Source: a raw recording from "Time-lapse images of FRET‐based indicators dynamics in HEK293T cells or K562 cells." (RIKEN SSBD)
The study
Clustered protocadherins are cell-surface adhesion proteins involved in neuronal self-recognition. The dataset tests FRET indicators of their binding between cells, comparing original with optimized linkers and matched with mismatched protocadherin pairs.

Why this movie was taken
It is one of several recordings of the matched γB2 pair with original (pre-optimization) linkers. Two separately transfected live HEK293T populations were mixed and imaged 24 h later: one expresses mouse γB2 with the donor mTurquoise2 in EC1, the other γB2 with the acceptor Venus in EC5; both lack the intracellular domain. Top, cyan: donor (405 nm excitation). Bottom, yellow: acceptor excited directly at 515 nm, not a FRET channel. Both panels show the same 27.6 x 7.2 µm field at a cell-cell contact (one confocal plane, 60x, 0.046 µm per pixel). 60 frames, about 1.06 s apart, 0 to 62.3 s. Between frames 10 (9.5 s) and 11 (10.6 s), a full-power 515 nm pulse was aimed at an undrawn circle 2.8 µm wide, about 82% from the left and 40% from the top of each panel, to bleach Venus. Lightly smoothed, fixed contrast per channel, no drift or fading correction; the brightest donor pixels saturate.

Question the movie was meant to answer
Does donor brightness in the targeted spot change after the pulse, compared with the rest of the contact, and how does the acceptor signal there behave over time?

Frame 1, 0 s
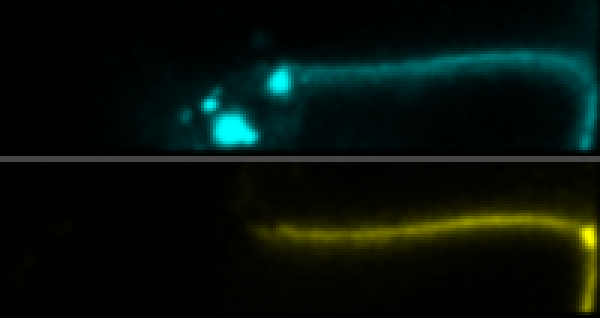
Two HEK293T cells are pressed together, and γB2 protocadherin from each has gathered along their shared border. From other work, clustered protocadherins bind in trans by antiparallel overlap of EC1–EC4, while membrane-proximal domains pair in cis, so matched molecules can build zipper-like arrays between membranes. That geometry should bring mTurquoise2 in one cell's EC1 near Venus in the partner's EC5. If they are close enough, Venus drains energy from the donor and dims it; destroying Venus locally should then brighten the donor there. Afterwards, any Venus return would report how freely acceptor molecules exchange within the contact.

Before the pulse, donor and Venus follow the same continuous, gently curved junction, which turns sharply at one end, and both are faint away from it. This fits trans-binding trapping both partners at the contact, but overlap at light-microscope resolution cannot prove binding or FRET. The large donor bodies near the junction's other end have no Venus counterpart, so they are probably γB2 in secretory or endocytic compartments of the donor cell rather than trans complexes. Venus concentrates at the sharp bend without an equal donor peak, perhaps from local acceptor-cell accumulation or folded membrane. The bleach target lies on the continuous junction, short of that bend.

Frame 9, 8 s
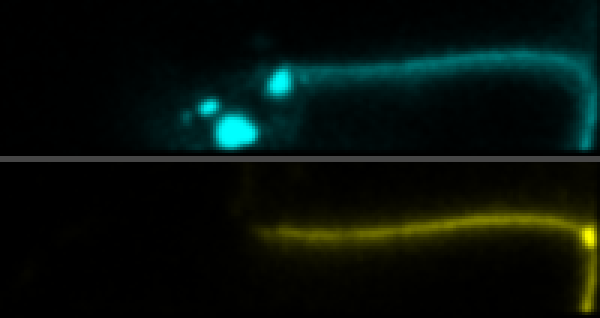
The adhesive contact holds steady over these eight seconds before the pulse. Donor and Venus keep the same course along the junction and the sharp bend, and the donor along the target stretch shows no clear trend beyond its 2% flicker. The two membranes therefore stay in register, and no obvious bulk gain or loss of γB2 occurs on this timescale. Steady brightness does not mean the molecules are immobile, because balanced exchange would look the same; the bleach is needed to reveal it. Venus dims smoothly by about 5–9% all along the contact, which mild bleaching from repeated 515 nm excitation would explain without any loss of protein.

Inside the donor cell, the γB2-rich bodies do change. The small one loses its trailing extension and becomes oblong by about 4 s, while the large one grows rounder. This mobility, still without matching Venus, supports their being intracellular compartments, probably jostled or remodelled by cytoskeletal transport, though movement through the focal plane could contribute.

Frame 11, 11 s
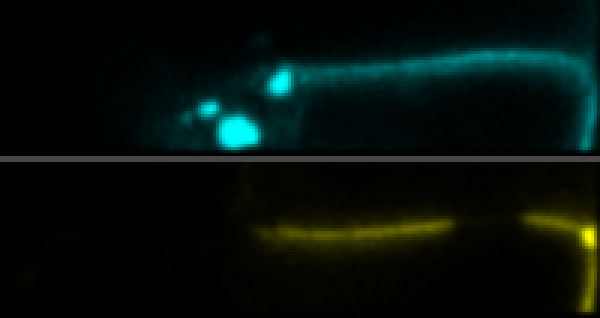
The pulse has destroyed Venus fluorescence on one stretch of the contact without removing the adhesion, and the donor there brightens at the same moment. The acceptor line is intact at 10 s, but at 11 s only about 6% remains across about 3.5 µm, slightly wider than the target, and stray light also dims Venus on the flanks by 5–10%. mTurquoise2 still runs unbroken through that stretch, so the donor cell's γB2 and membrane are still in place. The acceptor protein is probably there too, with its fluorophore dark.

If bound partners had been transferring energy to Venus, the donor should brighten here at once, with no need for γB2 to move or unbind. That is what happens: mTurquoise2 rises about 13% in a single frame, only along the bleached stretch, while the flanks stay within their 2% flicker. FRET release is the likely cause. Colour alone cannot prove it, because strong yellow-excitation light raised cyan proteins by 10–15% even without an acceptor in other work (PMC3072413); whether mTurquoise2 does this here is unknown.

The edges of the Venus gap are abrupt, falling over about 0.7 µm, so little acceptor has mixed across them in the first second or less. Trapping in trans and cis assemblies could explain this, though so early a view cannot exclude slow diffusion.

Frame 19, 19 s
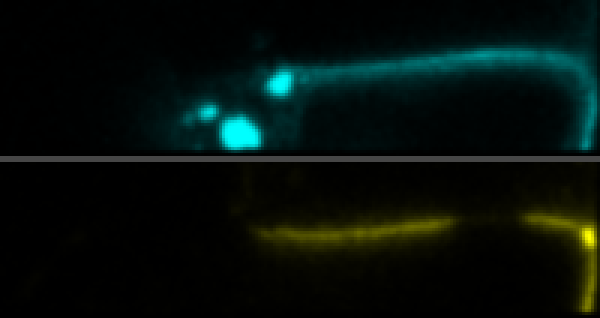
The acceptor γB2 is barely exchanging along the contact. Eight seconds after the pulse, the bleached stretch is still almost empty of Venus, and its flanks end nearly where they did at 11 s, with at most a slight softening of the edge farther from the bend. Venus in the gap does recover a little, from about 6% to 8% of its former level by 15 s, and then stops. This small return appears across the whole gap rather than creeping in from the edges, so it is probably some Venus leaving a reversible dark state, as other fluorescent proteins do (PMC4169462). In other cells, freely diffusing membrane proteins often spread a micrometre or more in this time, which would have visibly blurred the gap. Most acceptors here therefore seem held in place, probably by combined trans and cis binding. These constructs lack the intracellular domain, so anchoring through that tail cannot be the cause, although crowding could contribute.

With Venus still dark, any donor released from FRET should stay bright, and it does. mTurquoise2 in the gap holds about 15% above its level before the pulse, while the flanks are unchanged. A brief flicker is therefore excluded. The donor cell's γB2-rich bodies hardly move.

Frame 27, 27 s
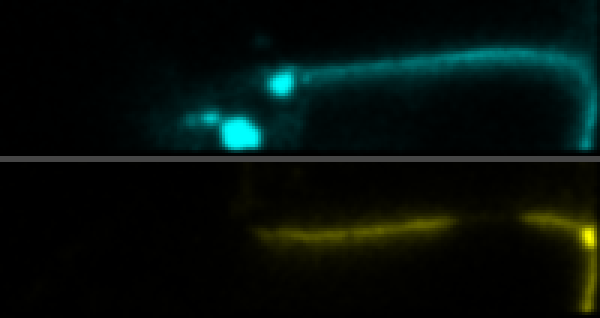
The acceptor γB2 stays locked in place. Sixteen seconds after the pulse, the gap holds only a trace of Venus and both flanks end where they did at 19 s, so the slight edge softening noted then has not progressed. If acceptors were exchanging even slowly, the edges should keep blurring as time passes. A shift this small over 16 s suggests effective diffusion of roughly 0.01 µm²/s or less, well below typical free membrane proteins in other cells. This strengthens the case for a lattice-like, multiply bound assembly; the related γB4 forms ordered zigzag arrays in HEK293T contacts when its intracellular domain is removed (PMC11830823). Crowding remains possible. Little fresh Venus-γB2 is visibly delivered here either.

mTurquoise2 in the gap keeps its step of about 14–15% over the flanks without climbing or fading, as expected if the released donors still face dark acceptors.

The contact itself is slowly bending: its middle has bowed about 0.15 µm toward the acceptor cell since the start, with donor and Venus moving together. Inside the donor cell, the smallest bright γB2-rich body drifts about 0.2 µm and dims while its larger neighbours stay put. It is probably a mobile vesicle, partly leaving focus or remodelling.

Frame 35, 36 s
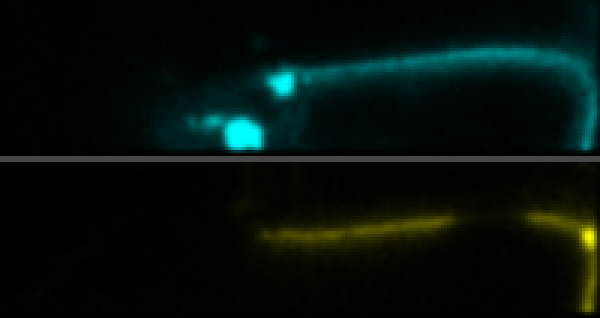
The acceptor γB2 shows no clear exchange, now about 25 s after the pulse. Venus remains nearly absent from the bleached stretch and neither flank advances into it, so the earlier limit on mobility holds with more time behind it. Lasting immobility does not require every bond to be long-lived. A γB2 molecule that unbinds in trans could be held by its cis neighbours and rebind on the spot, so individual bonds might turn over while the assembly stays fixed. The pulse also marks only the acceptor cell's molecules, leaving donor mobility untested.

mTurquoise2 in the gap stays about 14% brighter, relative to the flanks, than before the pulse. The excess keeps the width of the Venus gap, so it follows the stretch where acceptors are dark.

Inside the donor cell, the largest γB2-rich body creeps 0.1–0.2 µm while the contact bows by less than 0.1 µm, supporting intracellular movement rather than whole-cell drift. The small body beside it dims further, to about three-quarters of its 27 s brightness, probably remodelling or leaving focus.

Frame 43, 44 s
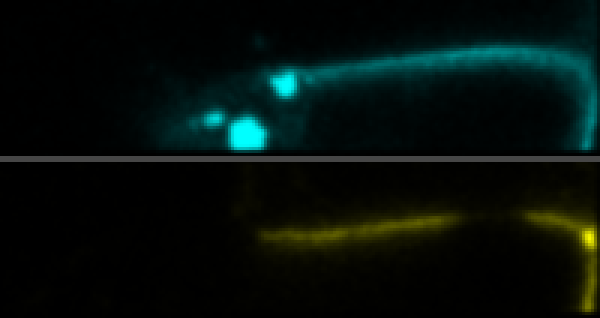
The acceptor γB2 still shows no clear exchange, now about 33 s after the pulse. A shortage of fluorescent neighbours cannot explain this, because roughly 9 µm of Venus-bearing contact borders the gap on one side, and the bend holds a dense pool on the other. That pool also stays a compact peak instead of spreading along the junction, which fits molecules held in place there too. Both flank edges look marginally softer. The intact Venus line softens as well, so a slight tilt or focus change could account for this without real mixing.

mTurquoise2 remains continuous across the gap and still about 14% above its earlier level relative to the flanks.

Inside the donor cell, the small γB2-rich body brightens again from about 38 s and becomes more compact. Its earlier dimming was therefore not lasting loss of protein; it probably moved through focus or gathered up its extension. The two larger bodies creep 0.1–0.2 µm toward the bend. The contact's middle bows slightly farther toward the acceptor cell, about 0.3 µm in all, so the donor cell is slowly changing shape rather than drifting as a whole.

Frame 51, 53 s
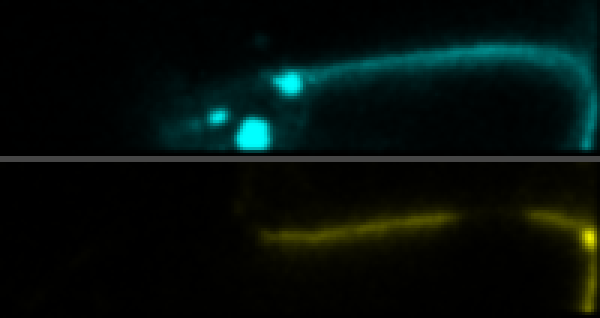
The acceptor γB2 remains fixed in the contact, now about 42 s after the pulse. Only a trace of Venus lies in the gap, which is still about 3.5 µm wide, and the softening suspected at 44 s has not progressed, which favours a focus change over real mixing. The edges have broadened so little that effective diffusion is roughly 0.001 µm²/s and at most a few thousandths, tightening the earlier limit. The unbleached Venus line is now nearly 30% dimmer than at the start. It fades smoothly everywhere, so repeated excitation is the probable cause rather than loss of γB2.

mTurquoise2 in the gap keeps an excess of about 13% over its flanks. The excess shrinks slightly because the flanks brighten by 2–3%, which would follow if their own donors are released as Venus fades there.

Inside the donor cell, all three bright γB2-rich bodies move 0.1–0.2 µm toward the bend, and the largest narrows as it shifts, mainly after 50 s. Their shared direction suggests that local cytoplasm or cytoskeleton carries them together, rather than separate vesicle runs. The contact's middle bows farther toward the acceptor cell over the same seconds, so both movements may belong to one slow change in donor-cell shape.

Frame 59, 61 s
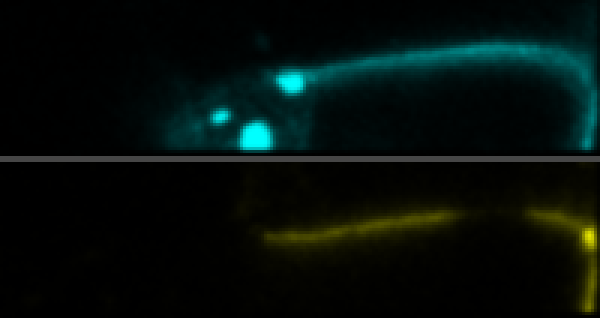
The acceptor γB2 stays locked in place to the end of this stretch. About 50 s on, the gap still holds only a trace of Venus and keeps its width, while the dense pool at the bend remains compact. The observation therefore gives a minimum lifetime for the assembly's arrangement, not for individual bonds, since local rebinding would leave the same gap. Little new Venus-γB2 has been delivered or matured there.

mTurquoise2 along the bleached stretch is still about 13% brighter than before the pulse relative to the flanks. The original-linker pair therefore probably transfers a modest share of its energy, about one-eighth, averaged over bound and unbound donors. Fluorophore distance, orientation or unpaired donors could each keep it low.

The contact's middle has now bowed about 0.4 µm toward the acceptor cell. Inside the donor cell, the γB2-rich bodies creep about another 0.1 µm toward the bend, probably through continued local cytoplasmic movement. The dim haze around them, probably ER or other membranes, stops at a dark area that may be the nucleus.

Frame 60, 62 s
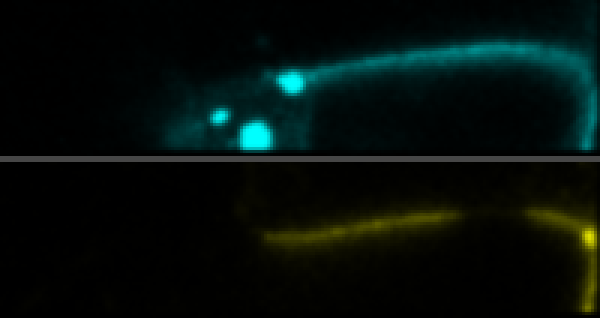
The contact does not visibly change over this last second. The acceptor γB2 has still not refilled the Venus gap about 51 s after the pulse, mTurquoise2 there keeps its excess of about 13% over the flanks, and the γB2-rich bodies in the donor cell stay put. Their drift toward the bend has paused or is too slow to show over one second.

The end of the contact gives separate support for trapping. Venus drops abruptly where the junction ends, and only a very faint trace continues away from it, probably the acceptor cell's free membrane. γB2 is therefore far denser where it faces a partner, as trans capture predicts, although this static pattern cannot measure binding strength.

Overall, the movie shows a stable contact with little acceptor exchange and a prompt, lasting donor brightening where Venus was destroyed. This fits energy transfer between γB2 partners with the original linkers. Mismatched pairs or donor-only contacts given the same pulse must show how much of the rise comes from the light itself.

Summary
Two HEK293T cells adhere through γB2 protocadherin, whose density along their shared border fits trans capture between matched partners. From other work, EC1–EC4 bind in trans and membrane-proximal domains pair in cis, so γB2 can build zipper-like arrays; γB4 without its intracellular domain forms ordered zigzags in HEK293T contacts (PMC11830823). Before the pulse (0–9.5 s), mTurquoise2 and Venus follow the same junction. By 11 s the pulse has darkened about 3.5 µm of Venus, and mTurquoise2 along that stretch brightens at once and stays brighter. Venus does not refill the gap by 62 s, so acceptor molecules exchange very little, with effective diffusion near 0.001 µm²/s. Many weak bonds and local rebinding probably hold them; crowding could add to this. The missing intracellular domain cannot be the anchor. For contrast, tail-less E-cadherin in cancer-cell junctions is only about one-third immobile (PMC4728362).

The contact also deforms slowly. Its middle bows about 0.4 µm toward the acceptor cell, and its faint Venus tip nearest the γB2-rich bodies retracts about 0.3 µm toward the bend. Those bodies, probably intracellular compartments, move the same way by about 0.5–1 µm.

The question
The movie answers both parts. Donor in the targeted spot rises about 13% in the first frame after the pulse and about 15% within a few seconds, against a flicker of 2%, while the rest of the contact stays level. The excess matches the width of the Venus gap and is still about 13% at 62 s; the small decline comes from a slow 3–4% rise of the flanks as Venus fades there. An apparent FRET efficiency of about 12–13% follows if the whole rise is release from Venus.

Venus in the spot drops to about 6% of its earlier level, recovers to 8% by 15 s, probably from a reversible dark state, and then gains nothing more. Venus elsewhere fades by about 30%, including a 5–10% step at the pulse.

Two other original-linker recordings show a similar donor rise of 16–18%, and three with optimized linkers show 34–60%, so linker choice strongly affects the signal. The caution is that strong yellow-excitation light alone can raise cyan proteins by 10–15% (PMC3072413), as much as the rise here. Mismatched pairs or donor-only cells given the same pulse would decide how much is true FRET.

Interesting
1. The Venus gap keeps its width but shifts about 0.15 µm toward the bend, mostly after 30 s, while the bend stays put. The γB2 array may be carried as a block with the deforming membrane. Confidence is low to moderate; focus change could contribute. Test: bleach several stripes and track them with a membrane dye, with and without actin inhibitors.

2. Venus is concentrated at the bend with no equal donor peak, and this spot stays compact. It could be folded acceptor-cell membrane or a cis-rich acceptor cluster. The mismatch is clear, the cause is not. Test: membrane dye, z-stacks, and cis-interface mutants.

3. The donor cell's γB2-rich bodies lack Venus and drift together. They probably hold secretory or endocytic γB2 that has not captured partner protein, carried by local cytoplasmic movement. In γA3, late-endosome routing depends on a cytoplasmic motif (PMC4660814) that these constructs should lack, which makes secretory compartments somewhat likelier. Confidence is moderate for compartments and low for the cause of drift. Test: Golgi, endosome and lysosome markers, then nocodazole or latrunculin.

